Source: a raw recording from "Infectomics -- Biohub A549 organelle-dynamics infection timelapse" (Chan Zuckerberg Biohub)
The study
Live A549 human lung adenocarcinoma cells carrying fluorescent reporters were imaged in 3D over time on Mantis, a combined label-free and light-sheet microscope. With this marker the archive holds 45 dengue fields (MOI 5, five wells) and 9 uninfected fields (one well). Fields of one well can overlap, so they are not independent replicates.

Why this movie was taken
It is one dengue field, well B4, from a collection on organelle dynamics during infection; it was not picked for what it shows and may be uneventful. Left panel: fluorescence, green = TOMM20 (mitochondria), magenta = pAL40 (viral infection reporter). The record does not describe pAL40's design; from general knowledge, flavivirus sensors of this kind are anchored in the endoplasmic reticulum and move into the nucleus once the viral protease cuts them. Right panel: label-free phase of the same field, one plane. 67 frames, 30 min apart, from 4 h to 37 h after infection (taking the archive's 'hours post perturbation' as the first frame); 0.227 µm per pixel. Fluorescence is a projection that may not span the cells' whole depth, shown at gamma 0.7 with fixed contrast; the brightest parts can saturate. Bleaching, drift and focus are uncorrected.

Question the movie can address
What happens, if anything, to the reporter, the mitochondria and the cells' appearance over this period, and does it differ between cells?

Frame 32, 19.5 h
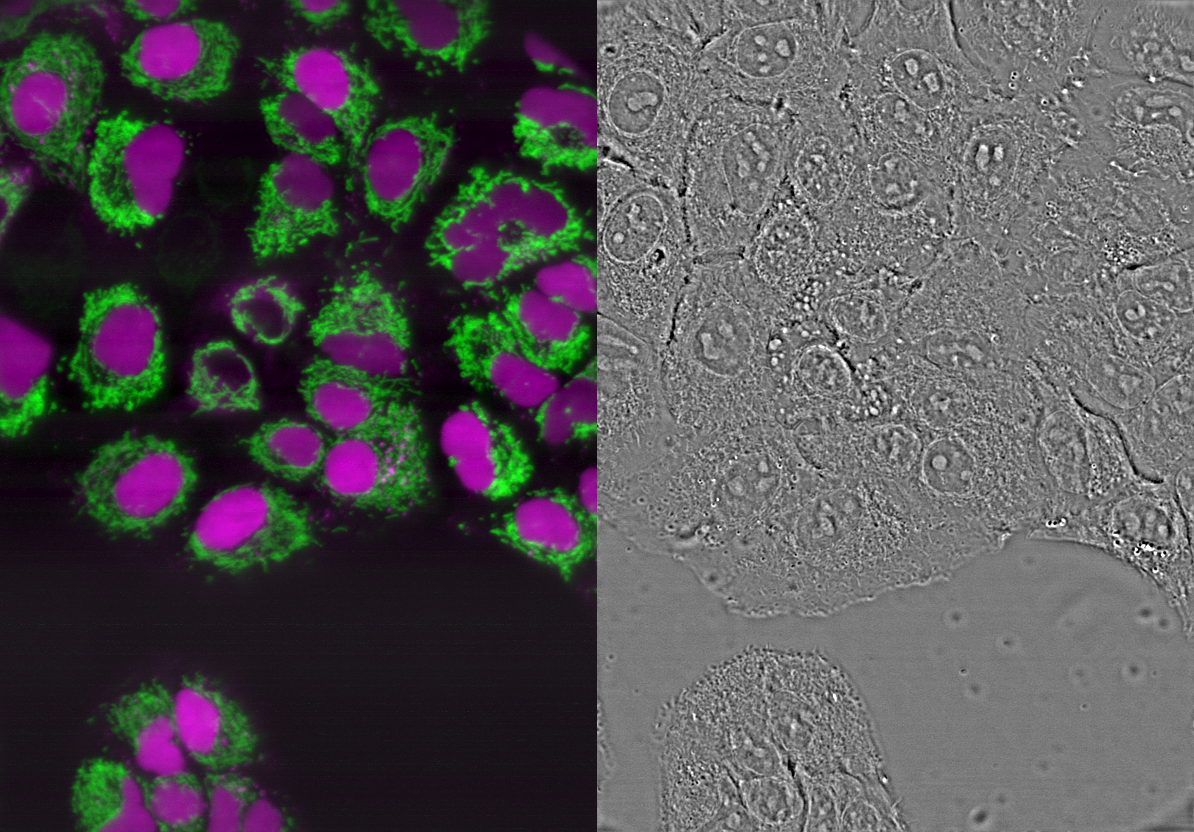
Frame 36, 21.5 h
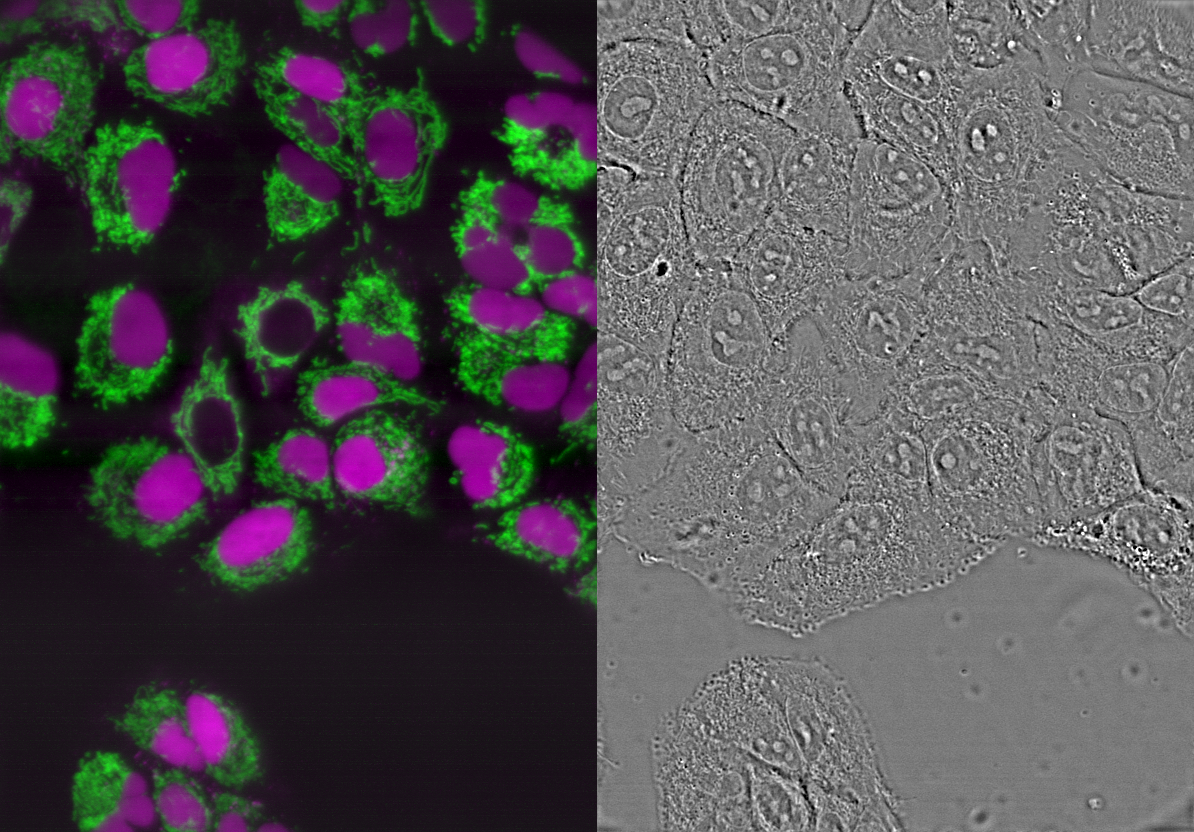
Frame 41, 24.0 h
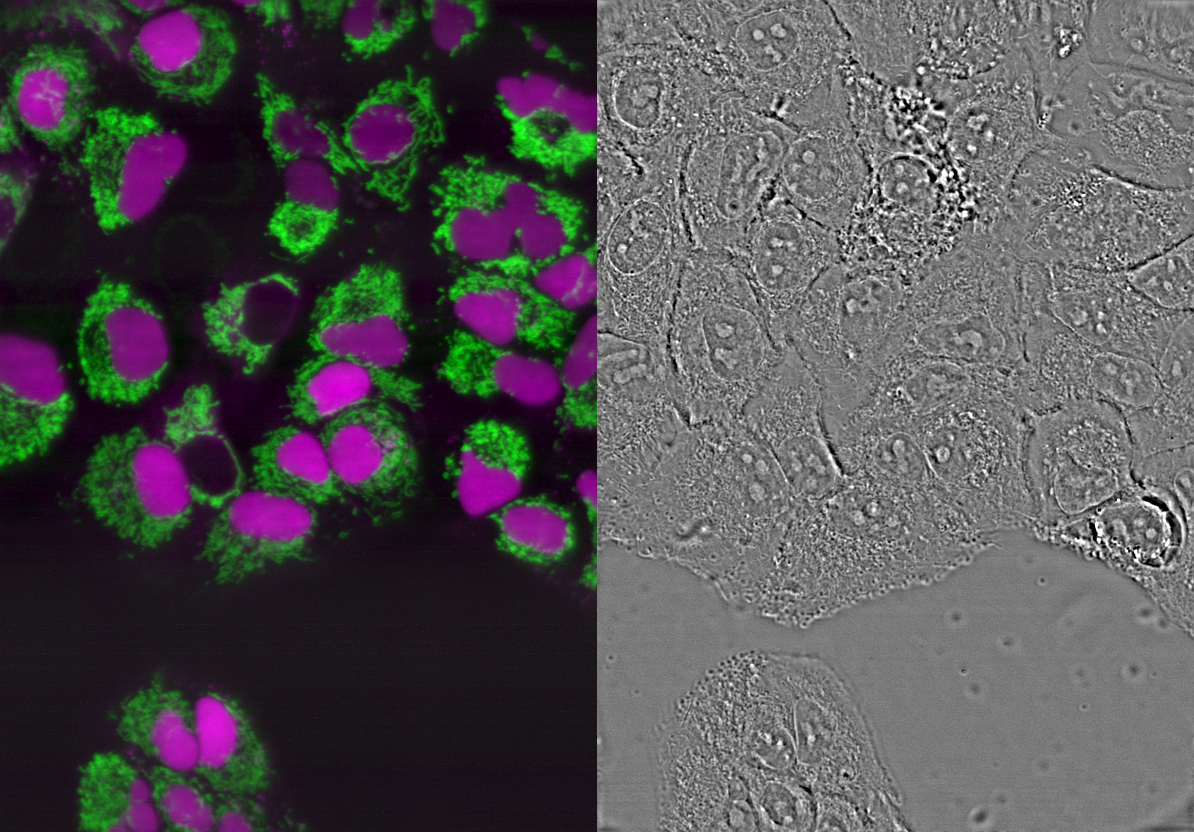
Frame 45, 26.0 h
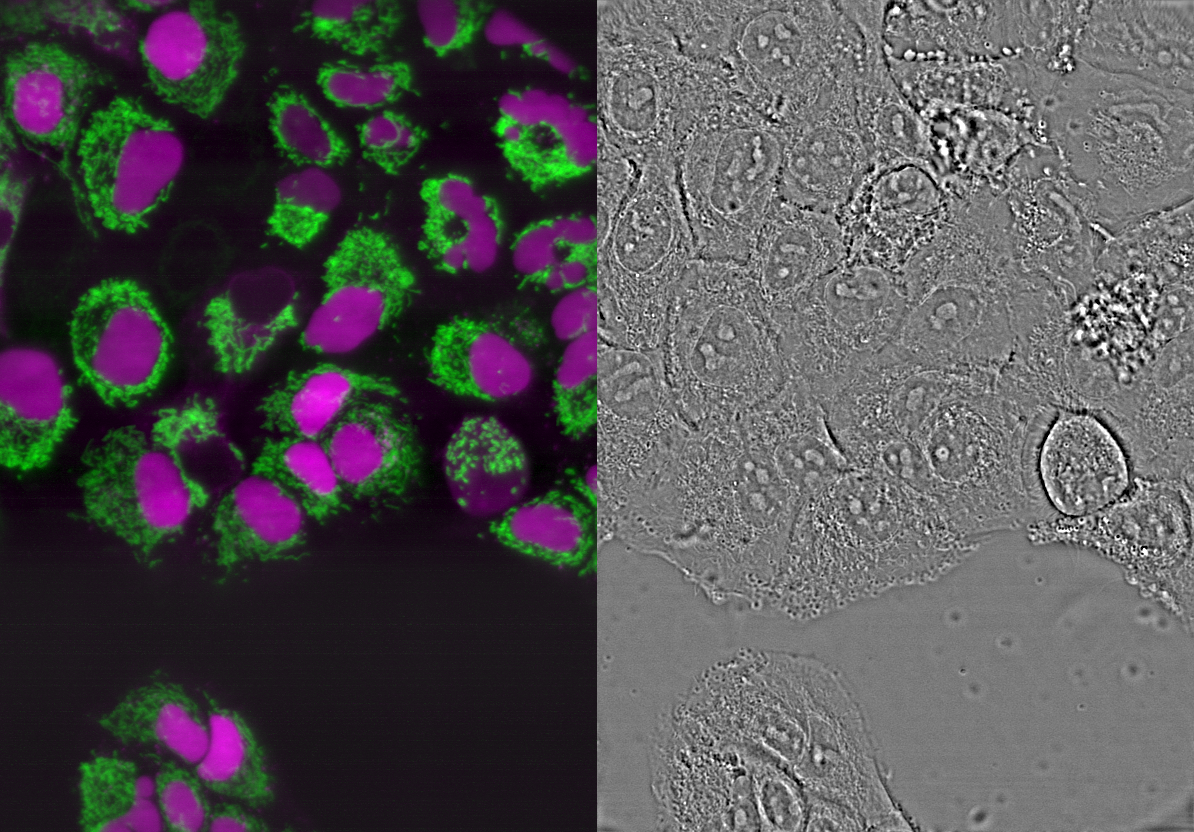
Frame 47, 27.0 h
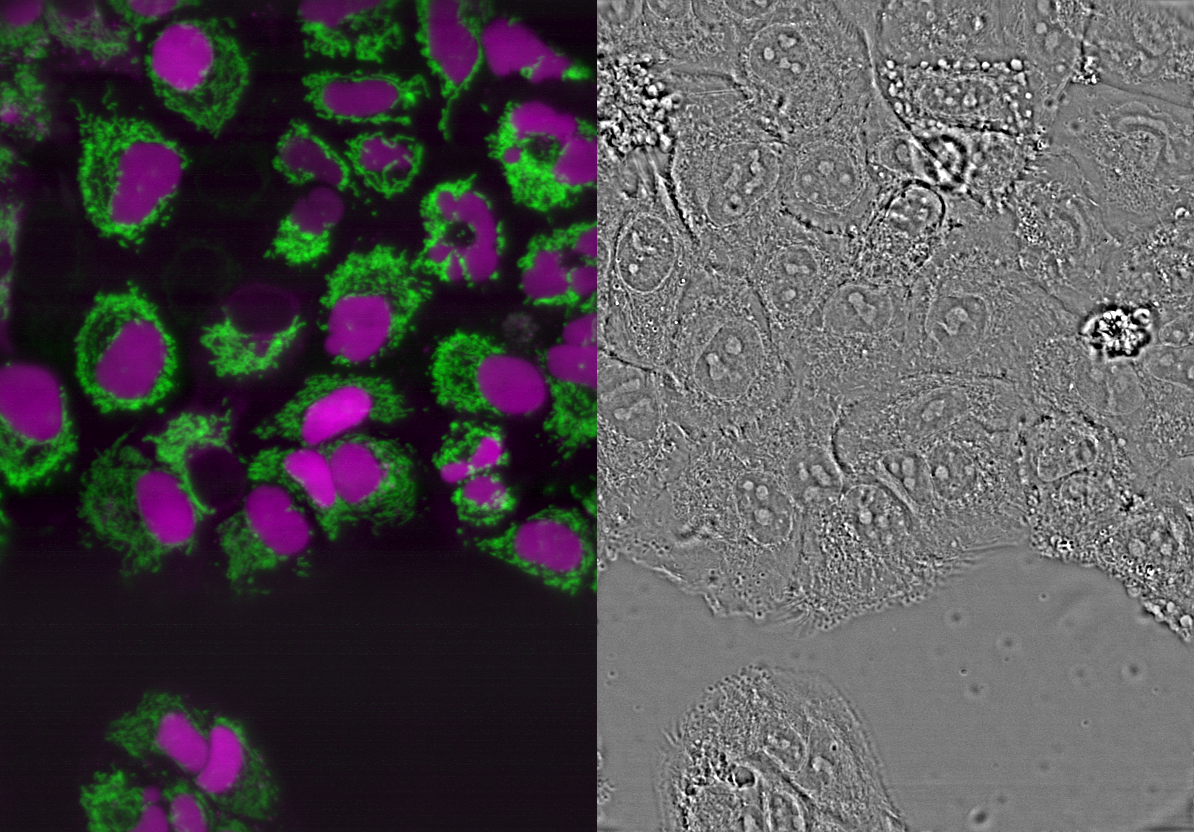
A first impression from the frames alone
Both sisters of one lineage exclude pAL40 through mitosis and for 18 h among responders. Frames: the mother's nucleus stays dark while neighbours respond. She divides at 19 h and both daughter nuclei remain far dimmer than those of adjacent responders to 37 h, and neither dies. Around 26-28.5 h the upper daughter shows a thin pAL40 outline at its nuclear edge, as expected if uncut sensor sits in ER continuous with the nuclear envelope. Inference: the state was set before division and shared by both sisters. The lineage may be uninfected, restrictive to replication, or cleave poorly. The neighbouring division at 19 h loads both nuclei at once, so mitosis alone does not release the sensor.

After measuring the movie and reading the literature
A dividing lineage that never triggers the dengue sensor
In a dengue-infected culture one cell and both of its daughters never moved the infection sensor into the nucleus, and the same was seen in two other wells, most simply because these cells escaped infection, although the virus itself was not imaged.

What is not tested comes first: no viral RNA, viral protein or interferon was imaged, and sisters were not compared with random pairs. What follows is about the sensor.

In this dengue-infected field nearly every cell moves pAL40 from cytoplasm to nucleus. One cell does not. Her nucleus is dark from 4 h, she divides at 18.5-19 h, and 2 of 2 daughters stay dark and alive to 37 h. The nuclear to cytoplasmic ratio is 0.18-0.49 in the mother and 0.51-0.83 in the daughters, against 5-8.6 for most of the movie in an adjacent responder.

The sensor is there. The mother's early cytoplasmic signal matches a later responder (130 versus 124), and an ER-like haze and nuclear rim are visible before and after division, for longer than the first reader said.

It repeats. Over three wells (B4, A3, B3), 4 of 4 followed divisions of dark mothers gave two dark daughters, though the last pair was seen for only about 1.5 h. Two other dengue wells showed no such lineage; in A4 an already partly loaded mother gave two weakly loaded daughters. Nuclear envelope breakdown alone therefore does not load the sensor. The reader's own comparison for this was flawed: the neighbouring mother was already loading (3.65 at 17.5 h).

Some measurements go against a perfectly intact sensor. After division the ratio rises and stays up (background-subtracted 0.46-0.81), above most uninfected points (-0.05 to 0.58, a sample biased low), and the daughters' cytoplasm fades faster than in the uninfected field. Stray light in a partial-depth projection may explain part of this; slight cleavage is not excluded.

The simplest account, about 70%, is that the mother had no established infection. Four dark founders against 114-160 roughly counted nuclei, about 3%, is what chance escape gives at an effective MOI near 3.5, but the count is small and both denominators are crude. The reader's inference that a state was set beforehand and shared by sisters is weak: an uninfected mother necessarily gives two negative daughters unless they are infected later. A stalled or poorly cleaving infection (about 15%) or heritable restriction (about 7%) remain possible. Interferon protection could add to escape; it is known in A549 cells with other viruses (abstract only).

The nearest paper opened, PMC9640912, images the same kind of reporter in dengue infection; the passages read do not follow a non-loading lineage through division. PMC9910831 covers heritable interferon fate. Searches were few and limited to open papers. What remains is a useful internal control, not evidence of a resistant lineage.

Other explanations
1. Infected but weak, stalled or poorly cleaving: about 15%. For: raised post-division N/C and falling cytoplasm; a slow, partly loading lineage exists in A4. Against: no progressive nuclear gain over 18 h and no death.
2. Pre-existing heritable restriction: about 7%. For: 4 of 4 concordant divisions. Against: concordance is expected without it; the cell touching the mother at frame 1 later loads, kinship unknown.
3. Too little sensor, or artefact: about 5%. Against: cytoplasm equals a later responder at frame 1 (130 vs 124); phase confirms the division; no sampled saturation.
Remaining few percent: unlisted causes. As an addition to the main explanation rather than an alternative, interferon from infected neighbours may have kept escaped cells negative (about 25%); no interferon readout, and second-round infection has little time to show.

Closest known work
Nearest opened: PMC9640912 (passages), an ER-anchored, NLS-bearing flavivirus protease reporter imaged live in DENV infection, translocation from about 8 h. Same principle (not shown to be pAL40). Left as new: a non-loading lineage followed through division; not in the passages read.
PMC12336820 (passages opened): same reporter family, cleavage kinetics by live imaging; lineage not addressed in passages read.
PMC9910831 (passages opened): transiently heritable interferon first-responder fate in mouse fibroblasts, sister pairs inferred. Different trigger and readout.
PMC9682998 (not opened, abstract): interferon protects bystander A549 cells between RSV and influenza; plausibility only.

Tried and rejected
Weak sensor: rejected for this lineage. Green bleed-through and saturation: rejected (nuclear green 0-23, none saturated). Mistracking: rejected with fluorescence and phase. Mitosis as the release step: 4 of 4 dark divisions argue against it.
Projection: the sheet is a partial-depth projection with row-wise background that changes over time (bands, black-clipped early), so low nuclear values include haze from above, below and bright neighbours; this could produce part of the post-division N/C rise, but not the roughly ten-fold gap from responders in the same frame. No excerpting: all 67 frames were available.
Automatic N/C segmentation failed as a census: it misses dim nuclei and picks bright cytoplasm in early and uninfected frames. The component count also finds 24-41 'loaded' objects in the uninfected movie, so it overcounts. Both serve only as rough denominators. A check returned no output. Two more unloaded cells at the top-left and left edge of B4 entered or lay at the border; history unknown, excluded. In B3 a second dark cell (N/C 0.63) divides or neighbours a division at frames 5-7; parentage unclear, not counted as a division.

